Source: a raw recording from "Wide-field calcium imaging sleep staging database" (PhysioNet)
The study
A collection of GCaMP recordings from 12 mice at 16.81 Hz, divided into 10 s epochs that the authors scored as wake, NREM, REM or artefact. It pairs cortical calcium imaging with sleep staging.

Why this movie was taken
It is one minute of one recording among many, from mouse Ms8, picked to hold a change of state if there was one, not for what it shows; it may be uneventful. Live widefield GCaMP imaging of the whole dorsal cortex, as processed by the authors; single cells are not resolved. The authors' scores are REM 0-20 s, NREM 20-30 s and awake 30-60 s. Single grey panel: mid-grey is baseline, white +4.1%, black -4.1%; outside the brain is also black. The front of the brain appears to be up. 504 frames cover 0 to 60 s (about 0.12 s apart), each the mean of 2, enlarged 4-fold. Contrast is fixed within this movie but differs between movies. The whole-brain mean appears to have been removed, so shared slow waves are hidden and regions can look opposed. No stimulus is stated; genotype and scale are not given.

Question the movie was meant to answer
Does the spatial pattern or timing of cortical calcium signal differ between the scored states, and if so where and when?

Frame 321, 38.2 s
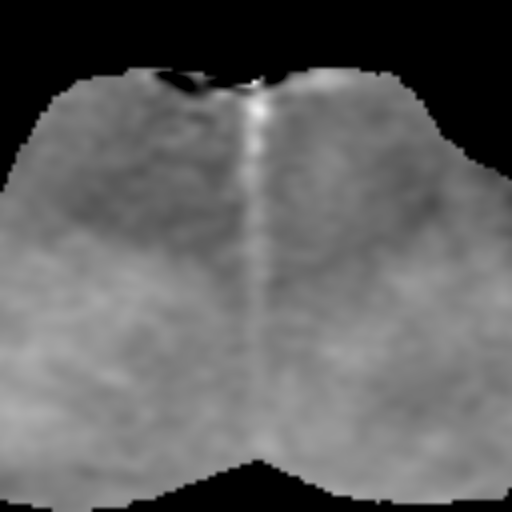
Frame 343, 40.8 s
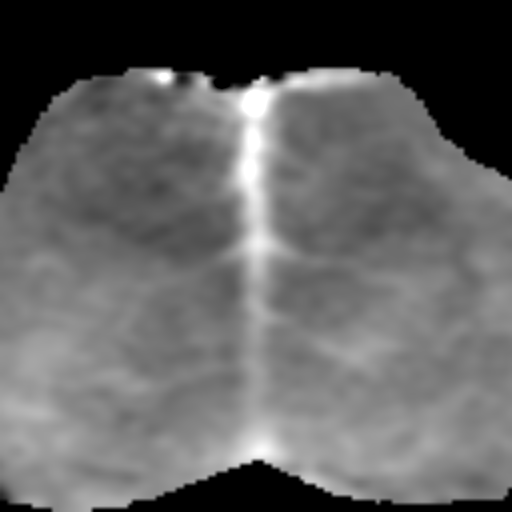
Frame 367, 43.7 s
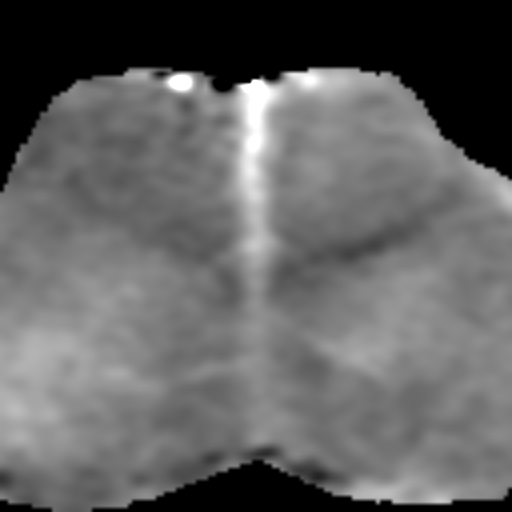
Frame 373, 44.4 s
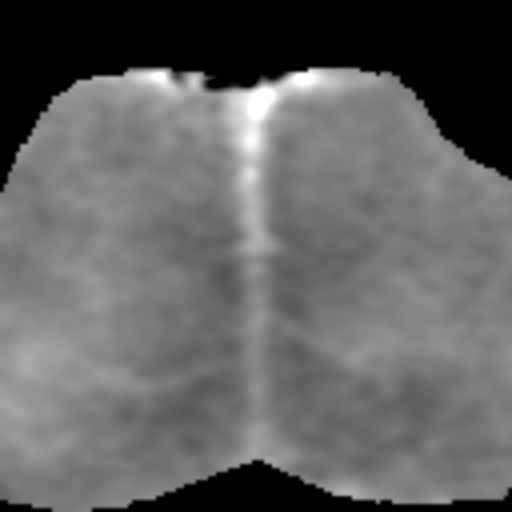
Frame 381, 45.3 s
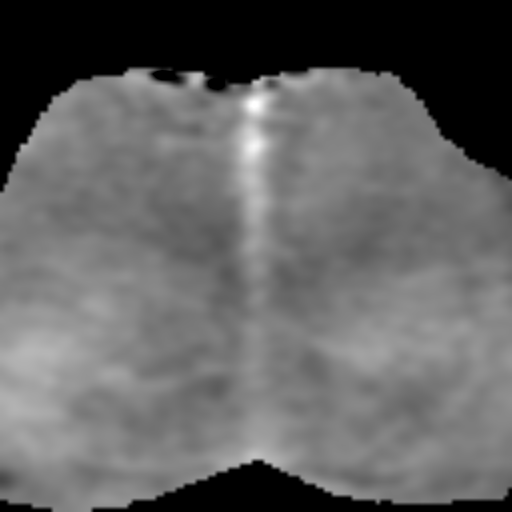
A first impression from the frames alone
The frontal low zone gains a sharp, straight V-shaped border several seconds before the vascular disturbance. The frames show paired oblique edges by about 35.9 s, clear at 37.6 and 38.2 s. They converge at the midline where a bright node with side processes stands out from 40.8 s. In REM (16.0-20.5 s) the boundary is more diffuse and less oblique. The notes invoked displaced tissue or a suture only from 43.7 s, but the edge precedes the 40.2 s event, so that abrupt shift cannot have created it. Inference: in an intact-skull preparation the V would match the coronal suture meeting at bregma, and a signal step there would mean that part of the waking front-to-back division comes from bone, marrow or dural blood, or from optical differences between skull plates. A true motor/sensory functional border is the alternative.

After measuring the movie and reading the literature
Frontal brain border was there from the start
A V-shaped line across one mouse's brain images was already present from the first seconds of dream sleep and mainly gained contrast before the mouse stirred; it looks more like a lasting border between front and rear than a new event, but these processed images cannot tell whether brain areas or the skull and blood above them cause it.

What cannot be known comes first. The movie is already mean-removed, paired-frame averaged and enlarged, with no raw image, reflectance, suture map or scale. The cause of the border is therefore untested, and everything below concerns one mouse.

The first reader saw a V-shaped rear edge to the dark frontal zone appear at 36-38 s, before a vascular disturbance at 40.2 s, and suggested the coronal suture. The V is there and precedes the disturbance, but is not new. From 0 to 40 s the best straight edge sits in the same place in 20 of 20 two-second windows on the left and 19 of 20 on the right. Mainly contrast changes: left height rises from 0.98% to about 1.5%, whereas slope divided by height rises only from about 0.11 to 0.125; the right shows no relative gain. A second fit found more left narrowing, beginning in NREM. Parietal signal beside the line rises as occipital signal falls, which may make the edge look crisper. Extrapolated to the midline, the V passes 11-17 px behind the bright node, so convergence on it fails.

The line recurs in the same mouse's second recording, clearly in one of twelve 5 s windows, in late REM, within 1 px. On the left, fast signals agree less across the line than within either zone in 5 of 5 state blocks, securely in 4; on the right, securely in only 1 of 5. That would suit two cortical territories. Yet a simulated fixed gain step, as from two skull plates, produces the same correlation seam once the whole-brain mean is removed, and a step that can reverse. The processing could therefore have produced both the seam and the waxing and waning; averaging or excerpting alone would not explain a fixed line in split halves.

The balance tilts to a cortical front-rear border (about 50%), because published sleep imaging finds motor cortex quiet and retrosplenial and visual cortex active in REM, with front-to-back organisation (PMC9653484), and because the line misses the node. Bone or dural blood remains a serious rival (about 35%), helped by a thin dark line parallel to the V at 43-44 s. Vessels constrict within seconds of waking from REM (PMC7758068), a plausible but untested setting for the 40.2 s event.

The record has no paper and searches did not find one. Verdict: the reader's timing is half right, the sharpening is overstated, the suture idea is neither shown nor excluded. An ordinary front-rear pattern with a useful caution about mean removal.

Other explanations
(1) Skull-plate, suture or dural-blood difference, about 35% as a material contributor. For: fixed, anterolateral as a coronal suture would be (established knowledge); thin dark line parallel to the V on the right at 43.3-44 s, -0.44%, midline row 69, 17 deg; simulated gain step of 30% with mean removal gives across 0.16, within 0.69-0.70, and a step following the removed global signal, r = 0.89, so it can wax, wane and reverse. A smooth gain ramp did not make a seam. My first argument that fixed gain could not lower correlation or reverse was wrong for mean-removed data. Against: V extrapolates 11-17 px behind the node; if 78 um/px and rear notch = lambda (both assumed), the node is about 4.1 mm and the V about 3.2 mm in front of lambda, placing the V behind a bregma-like node; the right side lacks a consistent seam. Weak evidence.
(2) Awakening itself sharpens the border, about 10%. For: left logistic width. Against: change begins in NREM, right relative slope is flat, the step disappears during later wake.
(3) Motion or the vascular event makes it, <3%: present from 0 s, frame difference flat to 40 s.
(4) Noise, <2%: split halves agree.

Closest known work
Nearest opened: PMC9653484: transcranial GCaMP6s in sleeping mice with global signal removed. Same: motor cortex suppressed and retrosplenial/visual cortex active in REM, motor most active in wake, anterior-posterior organisation in two networks (captions say Figs 1-3 show it; figures not viewed). Differs: passages read do not track edge sharpness or a suture. Left as new: only the fixed line and its contrast course in one mouse.
PMC7758068 (opened): arterioles constrict within seconds on waking from REM; possible setting of the 40.2 s event; no V border or GCaMP map in passages read.
PMC13012183 (opened): skull-clearing methods; passages found do not describe a suture step in signals.
PMC5648115 (not opened): cortical calcium functional connectivity, anaesthetised and awake.
PMC13408869 (not opened): intact-skull sleep imaging of blood volume and metabolism.

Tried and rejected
Per-column logistic fits: many right columns fail; ramp-biased. Texture correlation with the 36-39.5 s template: 0.50-0.98 over 0-50 s, but mixes step and vessels. Straight-edge search in other mice: no common registration. Main-movie edge fits at 40-44 s often lock onto node branches at -11 deg. 2D seam-line fit: too broad; the r = 0.74 between recordings may come partly from midline and mask rim. Correlation seam as proof of a functional border: rejected after a check. Right-hand seam: rejected as consistent after a check.

